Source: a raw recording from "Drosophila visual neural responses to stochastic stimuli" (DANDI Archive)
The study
The authors image neurons of the motion-detection circuit in the optic lobe of living fruit flies during visual stimulation. They alter ion channel expression in single cell types to ask how the timing of excitatory and inhibitory inputs relates to the speed tuning of the direction-selective T4 and T5 cells. Mi1 is an excitatory medulla input to T4 (light edges).

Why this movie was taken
It is one of many recordings made to measure response dynamics of individual cell types; this one is a control female with no manipulation listed (Mi1_GC6f). Single panel: two-photon fluorescence (930 nm excitation) of GCaMP6f in Mi1 neurons, brighter when calcium rises. The session used visual stimuli, but what was shown during this clip, and when, is not stored. The clip covers raw frames 1-780 of 11576, four averaged per movie frame (about 0.31 s each), 0 to 59.69 s. Times assume 13 Hz; the file's series header says 3 Hz, taken to be an error. Averaging blurs fast changes. Stored frames appear already motion-corrected, so jumps or black margins can occur. Uniform flicker or horizontal stripes are probably stray stimulus light. Smoothing 1 px, fixed contrast, no bleaching correction, enlarged 2x; spatial scale not recorded, orientation may be rotated or mirrored. No structures are labelled.

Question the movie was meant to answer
Does Mi1 calcium fluorescence change over time during the visual stimulus session and, if so, where and with what time course?

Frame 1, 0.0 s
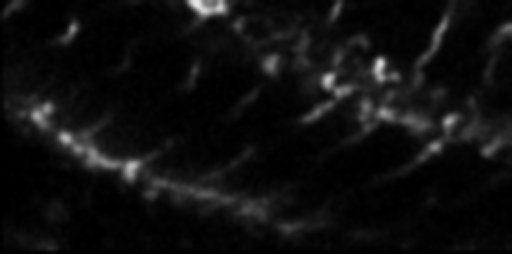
Mi1 neurons carry the light-increment signal down the medulla, one cell per visual column. From other work, L1 glutamate inhibits its targets through GluClα channels, with GABA receptors also contributing, so when light rises and L1 release falls, Mi1 depolarises and its calcium rises (PMC6845231). Its axon terminals are probably cholinergic (PMC5413067) and contact T4 dendrites in layer M10 (PMC5435463). How quickly that signal rises and decays helps set which motion speeds T4 prefers, so this control recording asks how Mi1 calcium follows visual input.

The arbors here lie in two zones joined by partly visible, roughly parallel neurites, as expected for columnar cells cut obliquely. The thin, beaded, curved band is probably the M9/10 output layer. The broader, patchier zone is probably the M5 arbor layer rather than M1, because neurites continue past it on the side away from the band, presumably toward M1. A bright, ring-shaped profile with a dark centre lies at the edge of this zone.

Terminals differ in brightness, strongest in several swellings at one end of the band and dimmer toward the other. A single frame cannot separate calcium from indicator expression or focal depth, so whether these Mi1 cells are resting or responding is still open; this frame serves only as a reference, not a proven baseline.

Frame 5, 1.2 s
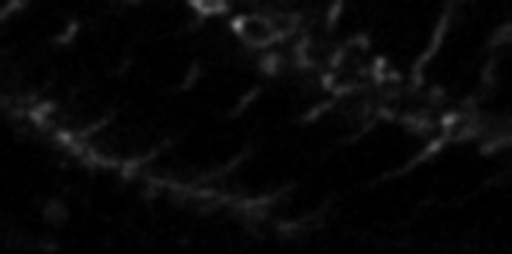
Several Mi1 cells are well into the decay of a calcium transient here, which suggests the 0.0 s frame caught them partly active rather than at rest. In the brighter stretch of the proximal output band, GCaMP6f climbs further by 0.3 s, then falls steeply to 0.9 s and more slowly to 1.2 s. Calcium entry has probably waned as these terminals repolarise, leaving pumps and buffers to clear it, though indicator unbinding and averaging also slow the apparent decay.

The columns do not fall together. One distal swelling has already dimmed by 0.3 s while its neighbour stays bright until 0.6 s, and a spot on a nearby ring-shaped profile brightens at 0.9–1.2 s. That argues against bleaching or a uniform loss of stray light, and fits columns seeing different local luminance histories, though a small focus shift could contribute.

The ring-shaped profile at the field edge loses nearly three quarters of its peak signal within a second. So large and fast a change fits a distal arbor cut in cross-section better than a soma.

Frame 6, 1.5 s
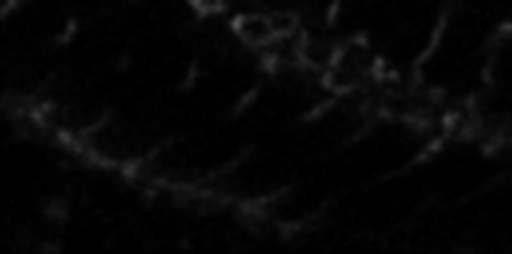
Mi1 calcium keeps falling, now in many columns at once: GCaMP6f dims along most of the proximal output band and in the distal arbors, and the spot on the ring-shaped profile that had just brightened loses about a third of its signal too.

A shared fall would fit a drop in light across many columns, with L1 releasing more glutamate, inhibiting Mi1 and closing its voltage-gated calcium channels. It could equally be clearance continuing after an earlier light increment, and the unknown stimulus leaves both open. The farther distal swellings lose nearly 40%, while some thin neurites hardly change, as expected if most calcium enters at synaptic sites.

The same arbors stay in place and in focus, which makes a large tissue shift unlikely. Several profiles, including parts of the second ring, keep their level, so a loss of excitation is also a poor explanation.

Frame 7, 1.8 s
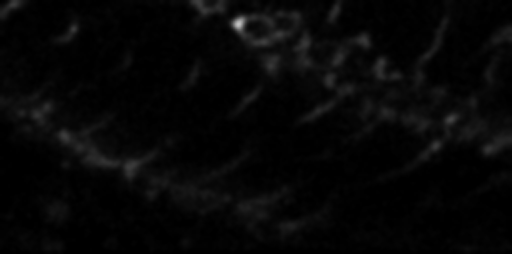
One distal Mi1 swelling regains calcium while most of its neighbours stay low. GCaMP6f more than doubles within 0.3 s in the spot on the edge of the ring-shaped profile, the same spot that brightened at 0.9–1.2 s and dimmed at 1.5 s. The ring wall beside it gains by about half, and a few other profiles, such as parts of the second ring and of the output band, gain by about a third; the remaining distal arbors and most of the band stay near their 1.5 s level. Because the rise is so uneven, a brief loss of excitation is a poor explanation for the earlier shared dimming; a real fall in calcium across many columns is more likely.

The rise is probably a local depolarisation, with calcium channels opening where one column sees light increase and L1 inhibition eases. Spot and wall rise together but unequally, so they may belong to one cell with its strongest calcium entry at a synaptic swelling. Arbor outlines also shift slightly, and a small, bright spot moving in and out of focus could mimic part of this fall and return, so this is not yet a proven second response.

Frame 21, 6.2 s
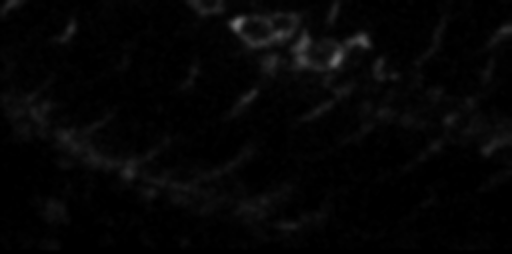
Mi1 cells respond twice in this interval. At 2.5 s the rise in the output band is moderate and strongest toward one end, while both rings go on gaining to 2.8 s, several-fold in all. The isolated spot's rise at 1.8 s now looks like the early part of this response rather than a focus artefact. Signals are low again by 3.4–4.0 s.

A second response follows at 4.3 s and has a likely cause. A faint uniform glow outside the cells, probably stray stimulus light, steps up at about 4.2 s. In its wake GCaMP6f more than doubles within 0.3 s along most of the band and in the farther distal arbors, as expected if brightening relieves L1 inhibition and depolarisation spreads to the T4-facing terminals. The band peaks at 4.3–4.6 s and is falling by 4.9 s although the glow lasts to about 6.2 s. That resembles the Mi1 response to light steps in other work, a peak decaying to a plateau within 2 s (PMC6845231).

Both rings peak later, at 4.6–4.9 s, and the second stays near its peak until 5.2 s before falling. Slower clearance or a later, longer drive to those columns could explain this. The edge profile and some short neurites barely change, so the glow itself does not produce the signal.

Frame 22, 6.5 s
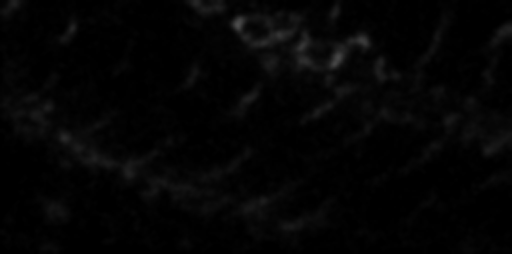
Calcium falls further in the two ring-shaped distal profiles while the T4-facing terminals have already reached their floor. GCaMP6f drops by a quarter to a third within 0.3 s along both rings, including the wall of the second ring that had stayed elevated, and in the swelling beneath the first ring. Most of the output band changes little, with only its hanging terminal and outermost end slightly dimmer, and several thin neurites hold. The loss therefore belongs to particular arbors rather than to the whole field, which argues against weaker excitation.

The stray stimulus light fell back just before this, at about 6.2 s, so a light decrement restoring L1 inhibition probably helps close the remaining calcium channels, leaving pumps and buffers to clear the rest. The band had lost its calcium more than half a second earlier, during the light, so its decay did not need darkness.

The ring walls remain brighter than the band, but this may reflect more indicator or more membrane in focus rather than higher calcium.

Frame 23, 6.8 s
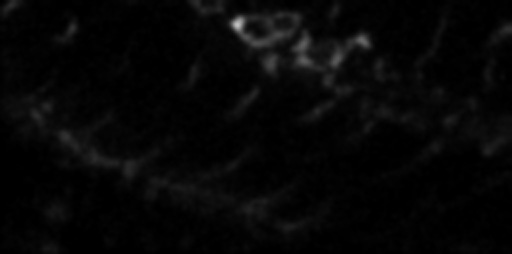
Calcium rises again within 0.3 s, mostly in the distal Mi1 arbors, ending the fall seen at 6.5 s. GCaMP6f increases more than two and a half times in the spot on the edge of the first ring-shaped profile and in the swelling just beneath it, and about doubles along the walls of both rings. The T4-facing output band and most thin neurites gain by only about 20–50%. This pattern fits fresh depolarisation opening calcium channels mainly in a few columns, with weaker activation elsewhere.

The stray stimulus light shows no step here, so a brightening of the whole screen is not an obvious trigger. A local change in the pattern could still ease L1 inhibition in these columns, or the drive could come from other inputs to Mi1.

Because gain differs so much between compartments, returning excitation light alone is a poor explanation. The first profile's paired loops become clearer, so a slight focal shift may contribute, and one averaged frame cannot yet establish the time course.

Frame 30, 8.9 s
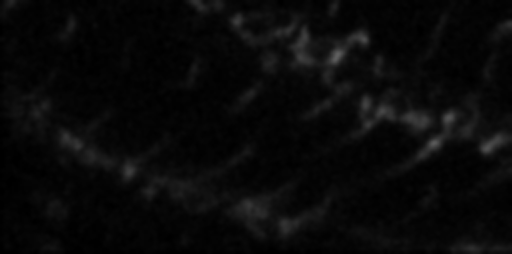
Two groups of Mi1 compartments respond in sequence. The first ring-shaped distal profile stays high until 7.1–7.4 s and has dropped sharply by 8.0 s, so the 6.8 s rise was a real response rather than mainly a focal shift. The output band gains no more than about half during that rise, so the strongest terminals of those cells probably lie outside this optical plane.

The stray stimulus light steps up again at about 8.2 s, and at 8.3 s calcium rises about fivefold along most of the T4-facing band and even more in the farther distal swellings; the second ring about triples and connecting neurites brighten. A light increment that eases L1 inhibition in many columns is the likely cause. The first ring barely joins in, which argues against an excitation change or the stray light itself.

Most of the band has lost about 40% by 8.6 s, whereas the farther distal arbors hold until then and lose nearly half by 8.9 s. The second ring falls about as quickly as the band, unlike at 4.6–5.2 s, so slow clearance is unlikely to explain its earlier plateau; a longer drive then is more plausible. All this decay happens while the stray light is still on, as expected for an adapting response.

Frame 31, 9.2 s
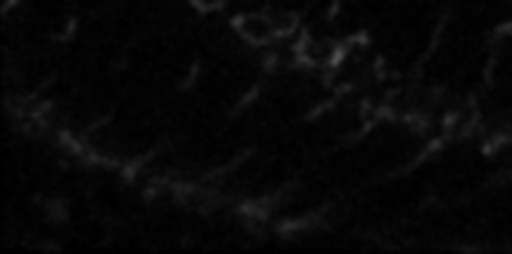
Calcium keeps falling steeply in the farther distal Mi1 arbors, which had held through 8.6 s. GCaMP6f again loses about half its signal there within 0.3 s, most in the broad swelling in the middle of that group, leaving a small spot and a faint arc. Halving in each of two successive steps looks like a simple decay after calcium entry has stopped, so clearance and indicator unbinding probably set its pace.

The T4-facing band loses about 15–35% and the second ring up to 30%, while the first ring, which had hardly joined the 8.3 s rise, loses about a tenth or less. The stray stimulus light is still on, so these cells are probably adapting, or receiving delayed inhibition, rather than answering a light decrement. A local darkening in those columns remains possible.

Several thin neurites hold their signal, including one beyond the distal arbors, which argues against uniformly weaker excitation.

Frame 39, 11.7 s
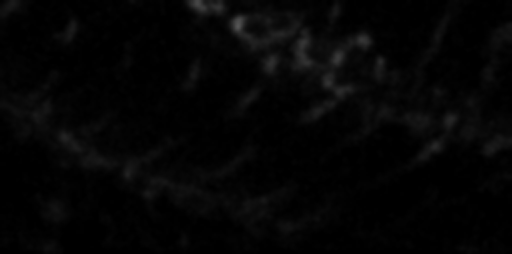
Mi1 cells settle into a quieter phase, then a group of distal arbors gains calcium before the next light step. The fall seen at 9.2 s continues: by 10.2 s GCaMP6f is low in the farther distal arbors and throughout the T4-facing band, and most of the band stays low afterwards. The uniform glow also drops back at 10.2 s in a single step, so about 2 s of stimulus light has probably ended and L1 inhibition now holds Mi1 calcium channels mostly closed. Stray light accounts for part of the darker background but not for the earlier decay of the arbors.

The second ring partly recovers between 10.2 and 11.1 s. Between 11.4 and 11.7 s the spot on the first ring nearly doubles, and the swelling beneath it, the swellings below the second ring and the farther arbors gain by half or somewhat more. The band barely changes. The glow has not risen yet, so this is probably a local or internally driven depolarisation in cells whose terminals lie elsewhere. The first ring has flattened since 10.5 s, so a small focus shift may contribute.

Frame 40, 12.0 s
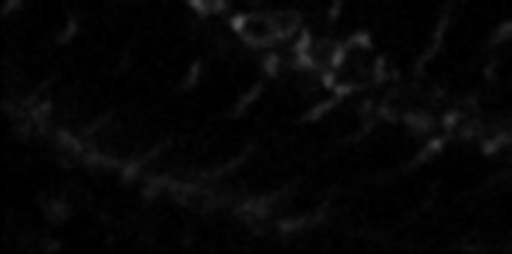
Calcium rises further in the farther distal Mi1 arbors and now also in the inner end of the T4-facing band, so both ends of this group of cells begin to respond together. GCaMP6f gains about 25–55% within 0.3 s in the small spot, the broad swelling, the swelling on the adjoining neurite and the neighbouring arbor at the end of the group. The inner end of the band gains by a similar or larger fraction, while its outer terminals change little. The profiles stay in place, so sideways movement does not explain the gain.

The stray stimulus light starts to rise within this same averaged frame. The frame therefore probably mixes the last moments of darkness with the first moments after light onset, when L1 inhibition eases and calcium channels begin to open. That mixing, together with slow indicator binding, would make a sharp step look modest.

The first ring stays near its previous level, so the response is again confined to a subset of columns.

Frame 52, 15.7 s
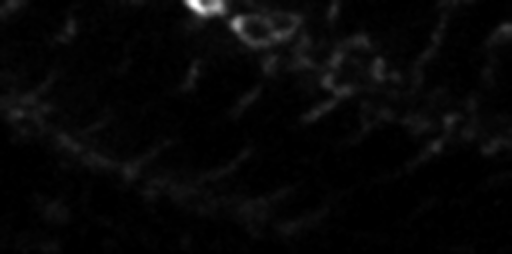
The distal Mi1 arbors and the T4-facing band respond together to a probable light step, and a different group of profiles follows slowly. The stray stimulus light steps up at about 12.2 s, and by 12.3 s GCaMP6f rises about fourfold in the farther distal swellings and the inner end of the band, and about twofold in the swellings below the second ring and the outer band, with their neurites brightening too. The gain at 12.0 s was therefore the onset of this response. The band is low again by 13.2–13.5 s, while the farther arbors have halved by 13.2 s and then decline more slowly to a low level by about 15 s. The light persists to about 14.2 s, so this decay is adaptation rather than an answer to darkness.

As that group declines, the first ring gains calcium gradually to 14.2 s, and the profile beside it at the field edge climbs severalfold and remains very bright at 15.7 s, after the stray light has gone. Opposite changes in neighbouring cells argue against stray light or a global excitation change; columns meeting light at different times, or with different response dynamics, fit better. The edge profile's persistence may mean prolonged drive or slow clearance, though tissue moving into view could add signal.

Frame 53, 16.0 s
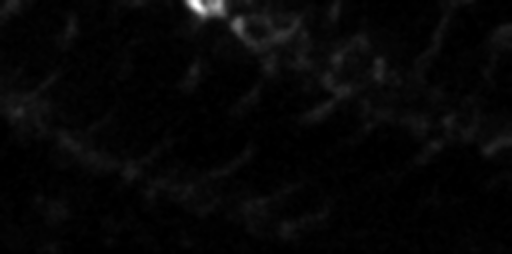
Calcium probably falls in the first ring-shaped Mi1 profile, but this step cannot be read as pure repolarisation. GCaMP6f in the ring's spot and walls drops by a quarter to a third within 0.3 s, and the swellings and neurite below the second ring dim to a similar degree. The stray stimulus light has been low since about 14.2 s, so L1 inhibition is probably in force over these columns, with calcium channels closed and pumps and buffers clearing the remainder.

The first ring's paired loops also lose part of their outline, however, and several neighbouring profiles soften together. A small tissue movement, partly out of the focal plane, therefore probably adds to the loss.

The bright profile at the field edge hardly changes and stays far above its neighbours, which still fits prolonged drive or slow clearance. The inner end of the T4-facing band and a swelling at the far end of the distal group also hold their signal, arguing against an equal loss of excitation everywhere.

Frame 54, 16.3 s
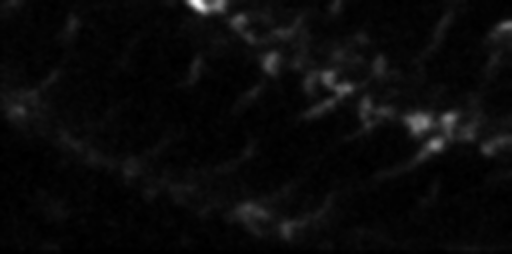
A subset of Mi1 columns depolarises again as the stray stimulus light steps up at about 16.2 s. GCaMP6f rises about four- to eightfold in the farther distal arbors within 0.3 s, and about threefold in the swellings below the second ring and the one beneath the first. The inner end of the T4-facing band rises about threefold and its connecting neurites brighten. These farther arbors and this end of the band also answered the light steps at 4.3, 8.3 and 12.3 s, so these columns probably share a visual-field region where light has just increased, easing L1 inhibition.

Most of the outer band hardly responds, except for a small gain at its outermost tip. Those terminals rose several-fold at 8.3 s and only about twofold at 12.3 s, so their answer to repeated light has faded, either because they adapt or because the pattern no longer brightens their part of the field.

The first ring loses another quarter or so, which argues against stray light or stronger excitation. Outlines are slightly blurred and the edge profile now shows a dark centre, so a small movement contributes, but it is unlikely to explain so broad a gain.

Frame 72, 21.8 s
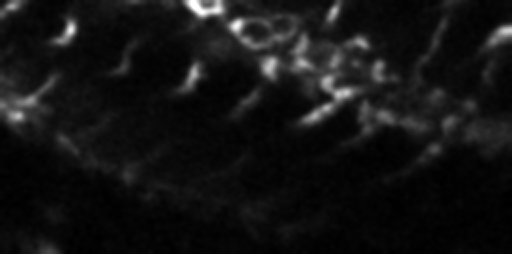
A slower, lasting calcium rise begins in some Mi1 cells while light-evoked responses continue on top. From 16.6–17.2 s GCaMP6f climbs steadily in several short neurites and in the outer end of the T4-facing band, reaching about four to six times its 16 s level by 21.8 s. The same neurites were already visible, only dim, in earlier frames, and they keep their position and thickness as they brighten. Tonic depolarisation with sustained calcium entry therefore explains this better than a new focal plane, although small tissue shifts after 18 s may contribute.

The first ring and the neurite below the second ring climb through the light epoch to about 18.2 s, then fall by 19.1–20.0 s after the stray light drops. The swelling beneath the first ring follows, dips at 19.1 s, then rises strongly from 19.7 s. The group active at 16.3 s has declined by 19.1 s and gives a weaker response at 19.7–20.3 s; the inner end of the band joins only at 20.3 s, just after the next light step. By 21.8 s the second ring has about tripled since 20.3 s, late in that light epoch, probably through renewed depolarisation.

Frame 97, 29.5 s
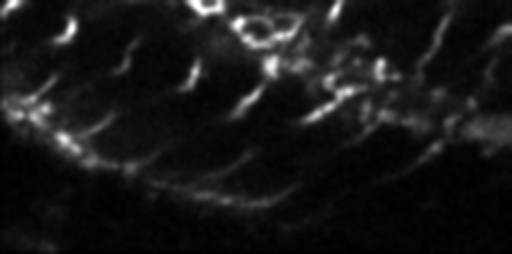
Mi1 cells still answer each light step, while a sustained calcium rise spreads into the outer T4-facing terminals. The second ring loses about 40% of its GCaMP6f signal by 23.1 s, after the stray light falls at about 22.2 s, while nearby outlines stay sharp; this supports a brief response at 21.8 s.

At 24.3 s, when the stray light returns, the inner end of the band and the farther distal swellings roughly double within 0.3 s and then decline. That frame is blurred by movement, but the next two are sharp and still elevated. The next step, at 28.3 s, nearly triples the farther swellings and roughly doubles the inner and middle band, and the middle band then holds its gain.

The outer terminals behave differently. From 24.3 s they and their attached neurite climb together, about fourfold by 27.1 s, and they stay high at 29.5 s through a dark interval. The neurite keeps its thickness, and short neurites nearby barely change. A tonic depolarisation that outlasts the light, rather than drift or a single light response, is therefore the better reading, though its drive is unknown. The first ring rises with these terminals, which weakens my 8.9 s view that its terminals lie outside the plane.

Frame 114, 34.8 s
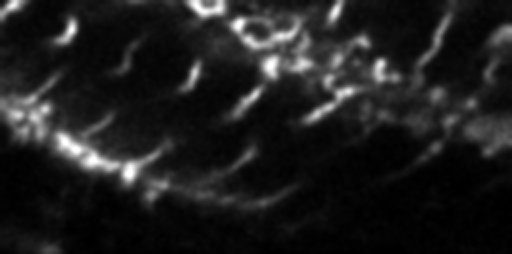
The sustained calcium rise moves inward along the T4-facing Mi1 band, terminal by terminal. GCaMP6f strengthens first in the outer swellings by 31.4 s, then pauses to 32.9 s. By 33.8 s the next terminals inward brighten, and by 34.8 s a hanging swelling and its attached neurite are three to four times brighter than at 29.5 s. Swelling and neurite brighten together, as expected if one cell depolarises and calcium enters along it to its terminal. The neurite keeps its thickness and position, so calcium explains this better than tissue drifting into focus.

The stray stimulus light falls back at about 30.2 s and shows no new step, so this climb over five seconds does not need a visible light onset. Tonic drive, reduced inhibition or a change of state could each produce it; the movie does not say which.

The neurite nearest the outer swellings and the middle of the band barely gain, which argues against stronger excitation. Swellings beneath the band's edge appear from 31.4 s and persist; some of these may be new tissue. In the distal zone the second ring about doubles in parallel.

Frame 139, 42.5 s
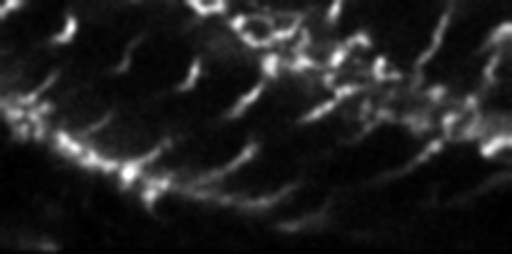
The lasting calcium rise reaches the inner terminals and the farther distal Mi1 arbors, and most cells then hold an elevated level. The hanging terminal stays bright through 42.5 s, and the next swellings inward gain by 37.2 s and also persist. In the farther distal arbors, swellings that had answered the early light steps roughly double between 35.1 and 35.7 s and do not fall back, so depolarisation there is now sustained rather than transient. No step in the stray stimulus light accompanies this.

Meanwhile a short neurite near the outer terminals fades somewhat, and a faint process beyond the inner end of the band gradually brightens. That process lies where terminals responded at 8.3 and 12.3 s, so returning calcium is more likely than new tissue.

One short process at the far edge of the distal arbors rises modestly by 38.8 s, holds, then about doubles between 41.2 and 42.5 s while adjacent swellings change little. It also responded strongly at 8.3 s, so a local depolarisation opening its calcium channels is probable, although its outline lengthens slightly and a small focus change may add to the jump.

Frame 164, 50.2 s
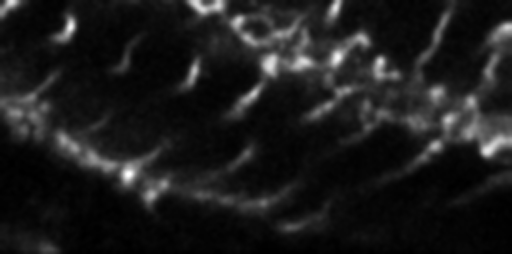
Calcium slowly subsides in two Mi1 groups while others stay elevated, with no fast shared response visible. GCaMP6f in the row of outer T4-facing swellings declines by over a third between 42.5 and 47.7 s and then slows. The swellings below the second ring and their neurite also lose more than a third by 50.2 s. The hanging terminal loses only about a fifth, although its attached neurite loses nearly half. The farther distal swellings hold.

This is much slower than the falls within a second or so seen earlier, so abrupt repolarisation is unlikely. The neurites keep their thickness as they dim, which makes focus drift alone a weak explanation, and bleaching would not spare some cells so well. A gradual waning of the tonic drive is therefore the likeliest cause, with some bleaching or drift possible.

The process beyond the band's inner end brightens slightly, so the two ends of the band move in opposite directions. The first ring loses its outline at 48.9 s and regains it by 50.2 s, pointing to brief movement. The far-edge distal process that jumped by 42.5 s remains bright, consistent with sustained calcium in it.

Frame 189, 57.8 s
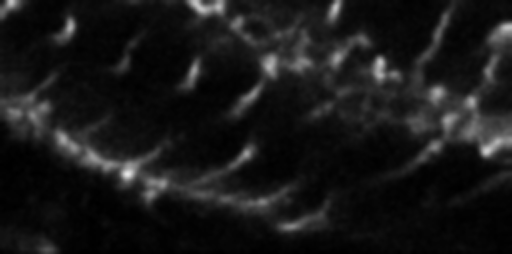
The central distal Mi1 arbors go on losing calcium signal while the inner part of the T4-facing band holds or gains, so the two ends of these columns are no longer changing together. GCaMP6f about halves in the first ring, in the swellings below the second ring with their neurite and in the fine arbor network beyond, and falls by over 40% in the second ring. The decline is steady across the interval. Over the same seven seconds the inner end of the band and the neurite leading into its middle brighten, and the hanging terminal loses only about a sixth.

Waning tonic drive in some columns and persisting drive in others could explain this. The decline continues between the brief blurs at 52.6, 54.8 and 56.6–56.9 s, which are movements, and it remains after sharpness returns at 57.8 s. Fine outlines fade in the arbor network, so slow drift or bleaching may add to the loss, but neighbouring distal swellings stay fairly bright, which argues against weaker excitation. No clear shared calcium rise appears.

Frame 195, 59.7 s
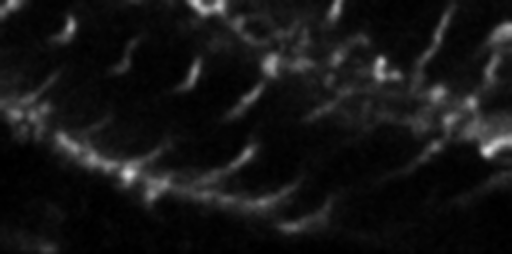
Mi1 calcium shows no clear response over these two seconds, and because the frames are consecutive, a transient like the earlier ones should not have been missed. GCaMP6f in some farther distal swellings dips at 58.5–58.8 s and largely returns by 59.1–59.4 s. The innermost terminal of the T4-facing band dips with them, by nearly half, and recovers most of its signal, while a neighbouring distal patch holds or brightens. Tissue that moved briefly through the focal plane would explain this better than several cells repolarising and depolarising again, though a small shared calcium dip is not excluded.

The central distal arbors end slightly dimmer, continuing their slow loss, whereas the hanging terminal and most of the band stay nearly steady. Mi1 is probably held near a constant membrane potential, as expected if luminance changes little and L1 inhibition stays even; the stray stimulus light also shows no step here. Across the movie, the clearest calcium transients, rising within about 0.3 s and falling over about a second in subsets of columns, come in the first half; later changes are slower and start from a higher level.

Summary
From other work, light increments reduce L1's glutamate release, which, together with GABAergic pathways, lets Mi1 depolarise (PMC6845231). Calcium then enters its distal arbors and the terminals that excite T4. I infer this chain here; only calcium is imaged.

Subsets of columns produce brief transients, the clearest at 4.3, 8.3, 12.3, 16.3, 20.3, 24.3 and 28.3 s. These are 4.0 s apart. The uniform glow outside the cells, probably stray stimulus light, steps up just before each one and stays up for about 2 s. Calcium rises within about 0.3 s and in most responding profiles decays over about a second while that light is still on, as expected for an adapting ON response. Other rises, as at 2.5–2.8 and 6.8–7.4 s, do not follow a light step.

From about 12–17 s a second process appears. Calcium climbs about five- to tenfold or more and stays up, first in the edge profile, then in short neurites and the outer band, later in inner terminals and farther distal arbors. From about 42 s it wanes in some columns and persists in others. The same neurites are visible, only dim, in the early frames and keep their thickness as they brighten, and a faint round profile beyond the band does not brighten. Focus drift or stronger excitation is therefore a weak explanation, though small movements and some drift occur.

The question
Yes, Mi1 fluorescence clearly changes. Fast rises occur in subsets of the T4-facing band, distal arbors and neurites, mainly at probable light onsets up to 28.3 s. A slow, lasting gain spreads between about 12 and 42 s. The stimulus record is missing, but the stray light makes it very likely that the fast, 4 s spaced responses are visually evoked. The 4.0 s spacing and 2 s light epochs also fit the assumed 13 Hz rate. No light step is seen before 4 s or after about 30 s, so the slow gain is not explained by visible light. Averaging and GCaMP6f kinetics prevent measuring Mi1's true response speed.

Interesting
1. Columns answer the same light step differently. The outer band responds strongly at 8.3 s, weakly at 12.3 s and hardly at 16.3 s, while the farther distal arbors and inner band respond each time. Adaptation or a pattern that changes from trial to trial could cause this (moderately sure). Aligning traces with the stimulus record and each column's receptive field would test it.

2. Mi1 shifts from brief transients on a low baseline to sustained calcium that moves inward along most of the band over about 20 s. A change of state, tonic drive, laser exposure or tissue condition could each do this (cause unknown). Repeating it without visual stimulation, with a calcium-insensitive red marker, would separate them.

3. The rings lag the band. At 4.3–4.9 s they peak up to 0.6 s later, and during later light epochs the first ring climbs slowly while the band decays. Either the distal arbor and terminal of one cell differ in dynamics, or the profiles belong to different cells (the latter likelier). Sparse labelling of single Mi1 cells, imaging both layers together, would decide.

